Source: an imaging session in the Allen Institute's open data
# Busy on grey, hushed by fast motion: the inhibitory cells of one column of mouse visual cortex

Inhibitory neurons are usually expected to work harder as the stimulus gets stronger. In this patch of primary visual cortex most did the reverse. While the mouse sat still, their average sustained activity on an empty grey screen was as high as under any contrast or speed of moving stripes. Strong contrast lowered it, and fast motion pushed two thirds of the cells down together. A small group, almost all lying 200 µm or more below the surface, behaved in the expected way. Strong, slow stripes did something else again: they set the whole inhibitory network ringing at about 4.4 Hz, a rhythm that all but vanished when the mouse ran.

## The circuit and the experiment

Other work has sorted cortical inhibitory cells into a few families. Parvalbumin (PV) cells inhibit the cell bodies of excitatory neurons and tend to follow the activity around them. Somatostatin (SST) cells inhibit dendrites and other interneurons, and favour large, strong stimuli. Cells that make vasoactive intestinal peptide (VIP) inhibit SST cells and are inhibited by them in turn. The Lamp5 family dominates layer 1, and the Sncg family is small. Here all inhibitory families were targeted with the calcium indicator jGCaMP8s, so they can be compared at the same moment. No cell's family is known, and excitatory cells were invisible.

The mouse was a five-month-old female, head-fixed on a running disc, with no task. Eight planes, each 400 µm square, were imaged about 11 times a second for 63 minutes. They lay 43 to 326 µm deep, from layer 1 to about the bottom of layer 2/3. They held 452 cell bodies with usable signals, after likely duplicates between planes were removed.

The mouse saw 1,093 drifting gratings in eight directions, each lasting 2 s and followed by 1 s of grey. Two blocks varied contrast from 5% to 80% at a drift rate of 1 Hz. They alternated with two that varied drift rate from 1 to 15 Hz at 80% contrast. On 27 blank trials no grating came, and six minutes of grey divided the session in half. The logged stimulus times ran 20 s early and were corrected; which grating was which was inferred from the log's ordering and checked against the responses, which confirm drift rates up to 4 Hz.

Activity is given as ΔF/F, the percentage by which a cell's fluorescence exceeds its own low baseline. Unless stated otherwise, numbers describe the last second of a grating, with the mouse still.

## Fast motion suppresses two thirds of the cells

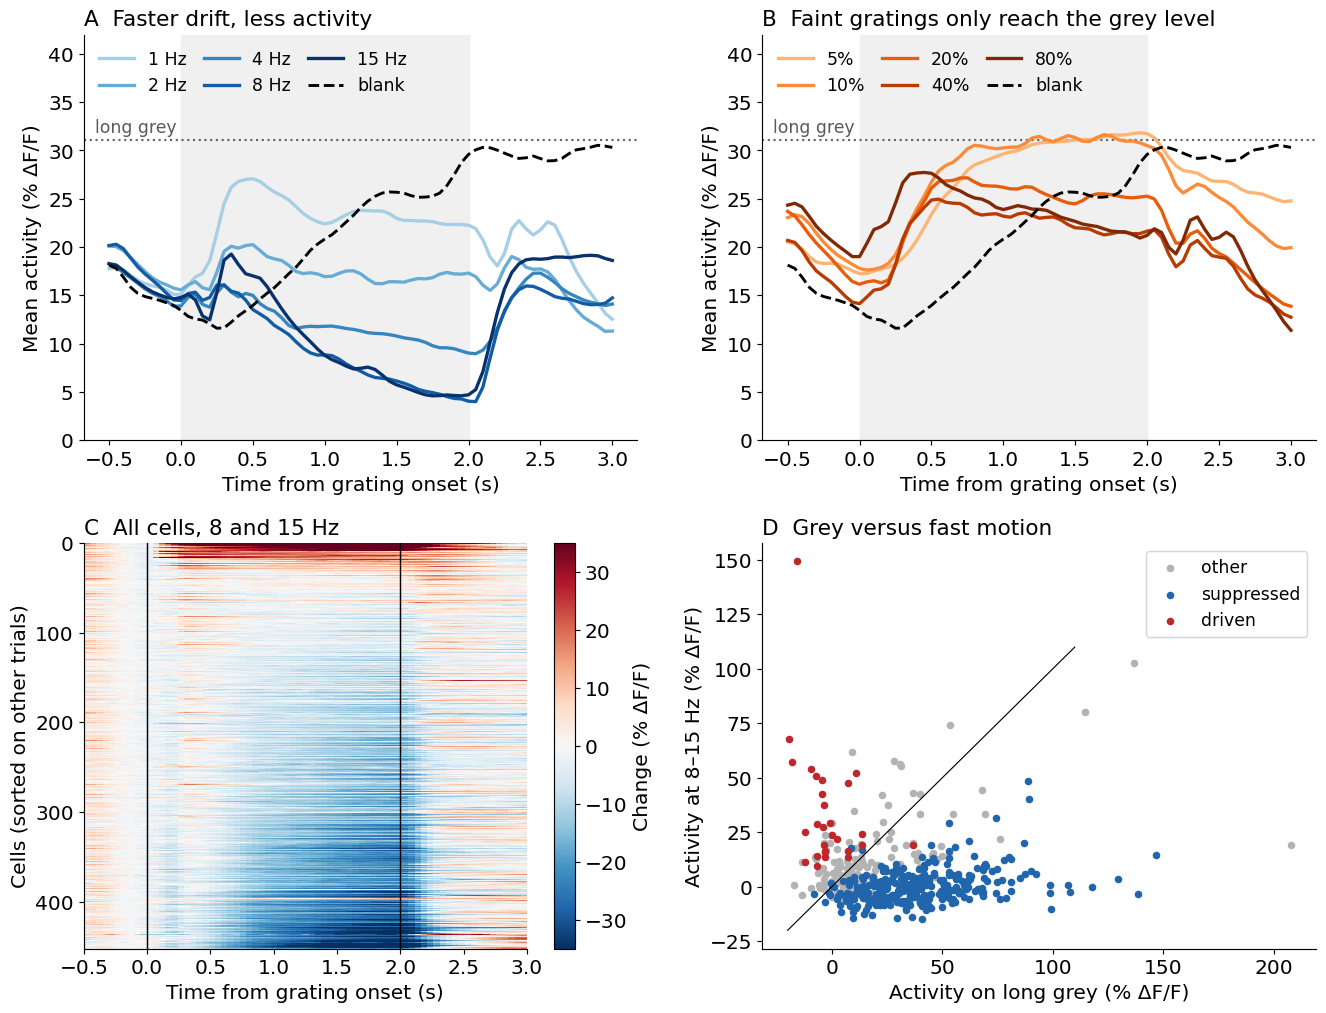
Mean activity fell steadily as the stripes moved faster (panel A). It was 23% at 1 Hz, 17% at 2 Hz, 11% at 4 Hz and 6% at both 8 and 15 Hz, against 25% on blank trials. Fast gratings therefore did more than fail to excite: they removed activity that would otherwise have been there.

At 8 and 15 Hz, 295 cells (65%) fell significantly below both their blank level and their level just before the grating (panels C and D). These suppressed cells averaged 40% on the long grey screen and about zero under fast motion. They lay at every depth, making up 70% of the shallowest plane and 44% of the deepest. Their signal dipped at 0.2 s, recovered briefly, and then sank for the rest of the grating, reaching the halfway point at about 0.8 s. Part of that slow fall is probably calcium decay: in estimated spiking, as many cells lay below their blank level, but only about 140 fell below their already low starting level. Within 0.4 s of the grating's end the group was back where it had started.

The group fell on 94% of 154 fast trials and for all eight directions. Each cell's change in the first half of the session predicted its change in the second (correlation 0.96). Drowsiness does not explain it, since 290 of the 295 also fell during running. Nor does stray light from the surrounding mesh of fibres, the neuropil: all 295 fell in uncorrected fluorescence, and a similar number were suppressed when the neuropil signal was subtracted in full. One very bright, nearly unvarying cell dimmed by only 0.5%, which argues against tissue movement or blood flow.

VIP cells are known to be suppressed by high-contrast gratings (Millman et al., 2020, eLife), and so are Sncg cells (Bugeon et al., 2022, Nature). But those families are minorities, too small to account readily for 65% of the cells. The likelier reading is that the whole local network loses excitation. Mouse visual cortex favours slower drift than its thalamic input does, so a fast grating might recruit some inhibition while failing to sustain the excitatory cells that feed most interneurons. That is a guess, and it predicts that excitatory cells here also fall below their resting rate.

## A deep minority goes the other way

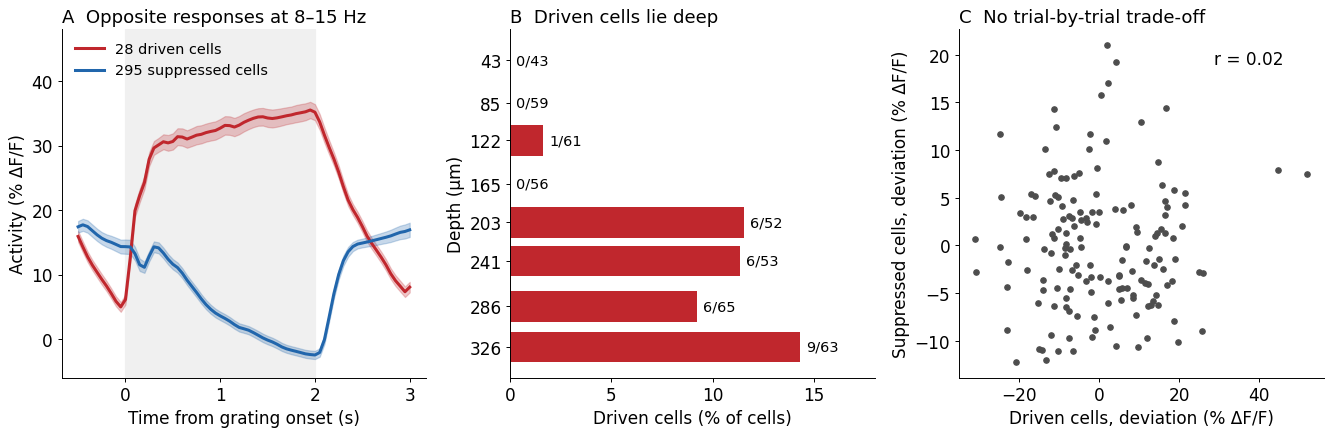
Twenty-eight cells (6%) were driven by the same fast gratings, rising above both their blank and their preceding level. Their position was striking. Only 1 of the 219 cells at 165 µm or shallower belonged to this group, against 27 of the 233 at 203 µm or deeper (panel B).

They mirrored the majority. They sat at baseline on the long grey screen and grew with contrast, from 13% at the faintest grating to 32% at the strongest. Under fast motion they jumped from 6% to 20% within about a tenth of a second, before the majority had reached its first dip, and kept climbing to 35% at the grating's end (panel A). They were not specialists for speed: their mean stayed between 27% and 38% at every drift rate. They simply kept going where the others gave out. Running roughly doubled their activity under fast gratings. Their rise was their own, because 24 of the 28 brightened in uncorrected fluorescence while the neuropil around them dimmed by 4%.

Silence on grey, a liking for high contrast and a boost from running all match published descriptions of SST cells. Since SST cells inhibit the other interneuron families, these few cells could be what holds the majority down. The timing fits, but two observations give no support. The driven cells were nearly as active at 1 Hz as at 15 Hz, while the suppressed group went from 20% to about zero. And on repeats of the same fast grating, a larger response in the driven cells did not bring deeper suppression in the rest (correlation 0.02; panel C). The two groups did lose the positive coupling they had under slow strong gratings (0.41) and faint ones (0.69). Inhibition might be cancelling a shared drive, or the suppressed cells might be too near their floor to vary. Both the SST identity and the causal role remain guesses.

## Grey is an active state, and recovery takes seconds

Contrast also worked backwards for most cells (first figure, panel B). Mean activity was 31% at contrasts of 5% and 10%, 25% at 20%, and 22–23% at 40% and 80%. In all, 314 cells (69%) were significantly more active under the two faintest gratings than under the two strongest. Only 47 (10%) showed the opposite, and 36 of those lay in the four deeper planes.

It would be easy to conclude that all 314 are tuned to faint stimuli. Yet the one long spell of grey also held the population at 31%, and 182 cells (40%) were more active on it than at any of the contrasts or drift rates, averaged over directions. The equal averages hide a split. About a third of the cells that preferred faint gratings did exceed their grey level, averaging 39% against 19%, and may be truly tuned to low contrast, as Millman and colleagues found for VIP cells. Another third stayed significantly below it.

The blank trials show why a faint grating looks so effective. About 1.3 s after the previous grating ended, mean activity stood at only 12%. With nothing on the screen it then climbed back to 30% by 3 s. The usual one-second gap thus delivered each new grating near the bottom of a trough.

Measured from that trough, activity rose by 13 percentage points under a 5% grating and by 11 under no grating at all. Of the 452 cells, 372 seemed to respond to the faint grating, but only 68 rose significantly more than on blanks. That count is conservative, since only 21 blanks found the mouse still. Faint gratings were certainly registered: they brought the rise forward, giving 9 points against 3 between 0.5 and 1 s.

The trough depended on what had come before. Activity sank into it after slow gratings, whereas after fast ones it rebounded from about 4% and stalled near 16%. A second after a 5% grating the population stood at 24%, and after a slow 80% grating at 12%. Even late in the next grating, 2 to 3 s after the strong one had ended, activity was still about 8 points lower. Strong stimuli probably leave behind adaptation or slow inhibition that lowers the network's resting drive. The recording cannot separate these, nor exclude that some of the rise on blanks reflects an expected grating failing to appear. The plateau's persistence through six minutes of grey favours plain recovery.

## Strong, slow gratings make the resting network ring

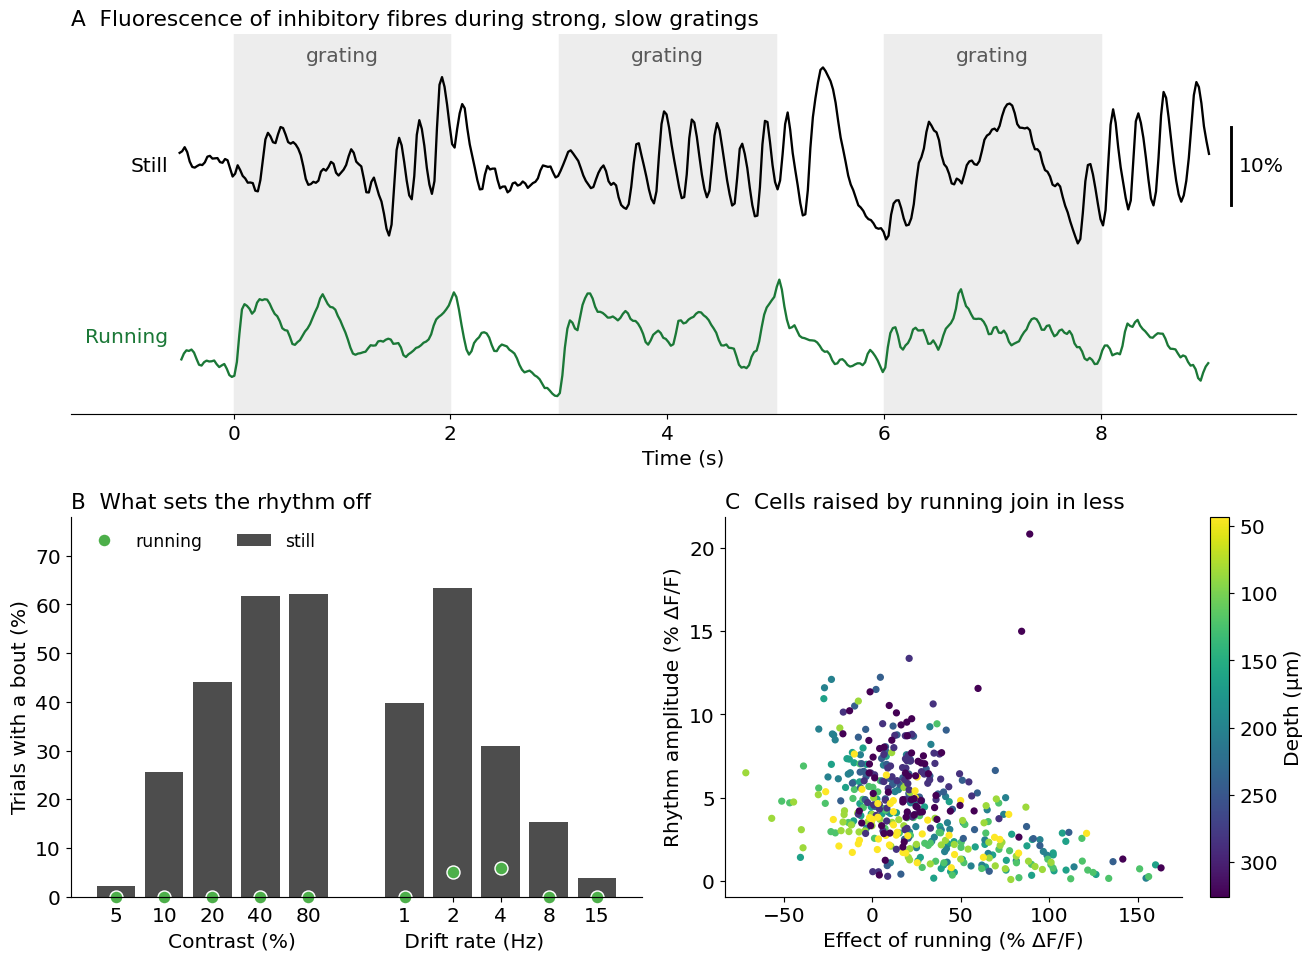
In the still mouse, the inhibitory neuropil often broke into regular waves (panel A shows chosen examples, at 40% contrast when still and 80% when running). Because the planes were scanned in turn, together they sampled these waves about 43 times a second. There were 329 bouts of at least four peaks. Their median frequency was 4.4 Hz, with the middle half between 4.2 and 4.8 Hz. A typical bout lasted about 1 s, and the longest 3.7 s.

The rhythm almost always needed both a stimulus and a resting animal. Bouts came 7.2 times a minute when the mouse sat still through gratings. Just one came in more than five minutes of stillness on the long grey screen. The share of trials with a bout rose from 2% at the lowest contrast to 62% at the two highest (panel B). Among drift rates it peaked at 2 Hz (63%) and fell to 4% at 15 Hz. The same 80%, 1 Hz grating evoked bouts on 62% of trials in the contrast blocks and 40% in the drift-rate blocks, but that gap was clear only in the second half of the session, so it may reflect the animal's changing state as much as the surrounding stimuli. Strong 1 Hz gratings evoked bouts on 143 of 259 still trials and on none of 45 running trials.

The stimulus did not set the pace. Gratings drifting at 1 Hz produced waves at about 4.4 Hz, and drift at 4 or 8 Hz nudged them only to just above 5 Hz. About half the bouts ran on after the grating had gone. Cell bodies joined in: 408 cells (90%) oscillated in phase with the neuropil, and 339 still did so with the neuropil signal subtracted in full. Even the driven and suppressed groups, opposed under fast motion, rose and fell together. Breathing can move the brain at similar frequencies, but it would hardly brighten nearly every cell at once, or spare the grey screen.

Neuropil waves were twice as large in the three deepest planes as in the shallowest, about 7% against 3.5%. Cell bodies showed the same gradient, although it weakened with full neuropil subtraction. The deep neuropil also responded about 1.6 times as strongly to running, so the gradient says little about where the rhythm arises.

Visually evoked 3–5 Hz oscillations are known from electrical recordings in awake mice (Einstein et al., 2017, Journal of Neuroscience), and these waves are probably the same phenomenon. Such oscillations have been tied to the loop between thalamus and cortex (Nestvogel and McCormick, 2022, Neuron), though their origin is debated, and familiar stimuli can promote them. Whatever the source, the interneuron groups here seem to be carried by one common input, without taking turns on any timescale that calcium imaging resolves. Under slow gratings, trials with a bout had somewhat lower mean activity, but a smaller preference for faint gratings remained on trials without one. The suppression by fast motion was deepest where bouts were rare.

## Running raises most cells and lowers a superficial few

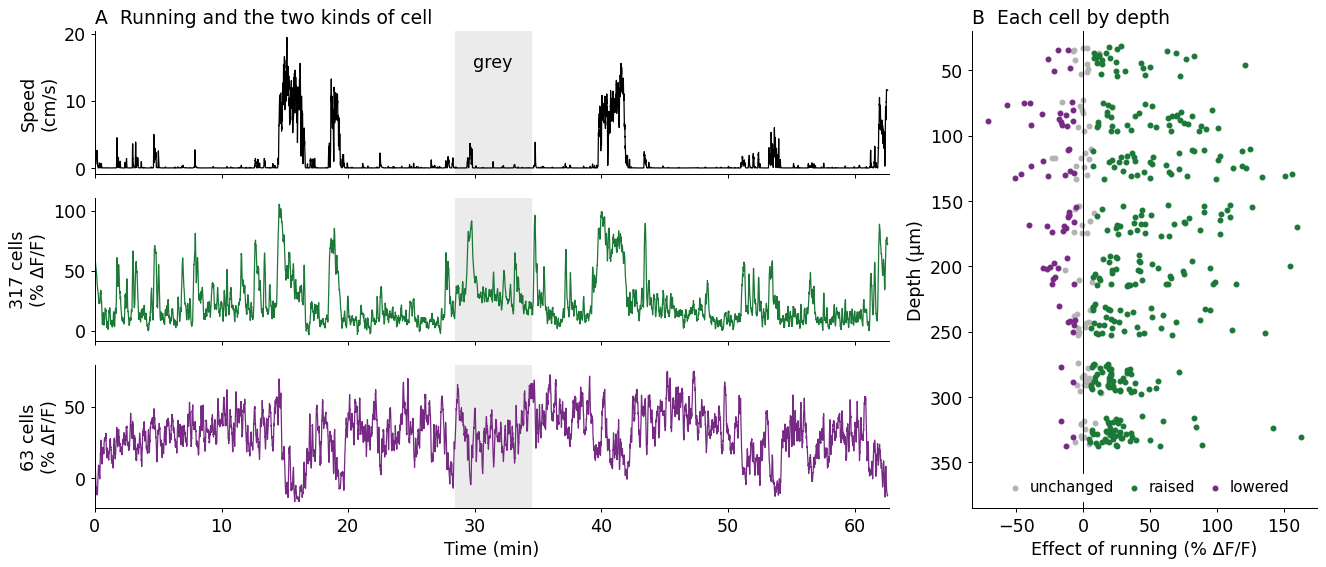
The mouse moved for 14% of the session, mostly in four runs, at a median 6.6 cm/s. Running lifted mean activity from 21% to 46%. With the stimulus matched, it significantly raised 317 cells (70%), by a median of 33 points, and some by more than 100. It lowered 63 cells (14%), by a median of 16 points. Each cell kept its habit between the two halves of the session (correlation 0.94).

The lowered cells were mostly superficial (panel B). They made up 18% of cells down to 241 µm and only 4% in the two deepest planes. They shared planes with strongly raised cells, and 62 of the 63 fell in both halves of the session. In uncorrected fluorescence, where the brightening neuropil works against them, 44 fell and only about 20 significantly, so the weaker cases are less certain.

Speed itself was a poor guide. During the first long run, mean activity faded from 77% to 20% while the mouse held about 9 cm/s. That run began just as fast gratings first appeared, which may have contributed. During the second long run activity slipped from 72% to 60% although speed rose from 7 to 11.5 cm/s. The raised cells also surged at times when the disc barely moved (panel A). They probably follow arousal, carried by acetylcholine or noradrenaline, more than locomotion, but no pupil measurement was available to test this.

A cell's response to running also predicted its part in the rhythm (third figure, panel C). The quarter of cells most raised by running oscillated with a median amplitude of 1.9%, against 5.3% in the quarter at the other extreme. The rank correlation across cells was −0.47, and the link survived allowing for depth and brightness. Part of it arises because the cells most raised by running were simply quiet during bouts, with a median activity of 12% against 30%. Bugeon and colleagues found the same trade-off among molecularly identified interneurons during spontaneous activity, with PV basket cells at the oscillating end and most VIP cells at the running end. This session suggests that a similar trade-off holds for a rhythm set off by vision.

## Almost no cell is silent or private

Cells that responded to nothing were nearly absent. In 447 of the 452, the response depended on which grating was shown, compared with shuffled trials. Only one cell showed neither that dependence nor a clear change at any contrast or drift rate. This partly reflects selection, since a silent cell is hard to see and 28 noise-dominated cell bodies were set aside. It also reflects counting decreases as responses. A search for excitation by fast gratings alone would have called more than nine in ten of these cells unresponsive.

Activity was dense. On a sparseness scale where 0 means equal activity under all 80 gratings and 1 means activity under just one, the median cell's estimated spiking over the whole grating scored 0.35, and only 40 cells exceeded 0.6. The median cell produced 6.5 clear calcium peaks a minute, with the middle 80% of cells between 2 and 12. A typical peak was 66% ΔF/F high and 1.3 s wide at half height. Such peaks probably mark swells in continuing firing and not single spikes. The average pair of cells was correlated at 0.26, and one shared fluctuation accounted for a third of all variance.

Direction of motion mattered to 318 cells (70%), but tuning was broad, with a median orientation selectivity in estimated spiking of 0.14 on a scale from 0 to 1. That is expected of cells that pool many differently tuned neighbours. Together the weak biases were informative. On held-out trials the population identified which of eight directions was shown 88% of the time for strong slow gratings, 68% for fast ones and 56% at only 5% contrast, where chance is 12.5%. Neither a suppressed population nor one sitting at its grey level was blind to the stimulus.

## What this column suggests

In this one mouse, on one day, the upper layers kept a high level of inhibitory cell activity when there was nothing to see. Strong or fast stimuli lowered that activity in a large, widely spread majority and raised it in a small, deeper minority. A strong, slow stimulus met a steady network when the mouse ran, and often a ringing one when it rested. Whether the minority really are SST cells, and whether they cause the suppression or merely escape it, would take molecular identification and selective silencing to settle.

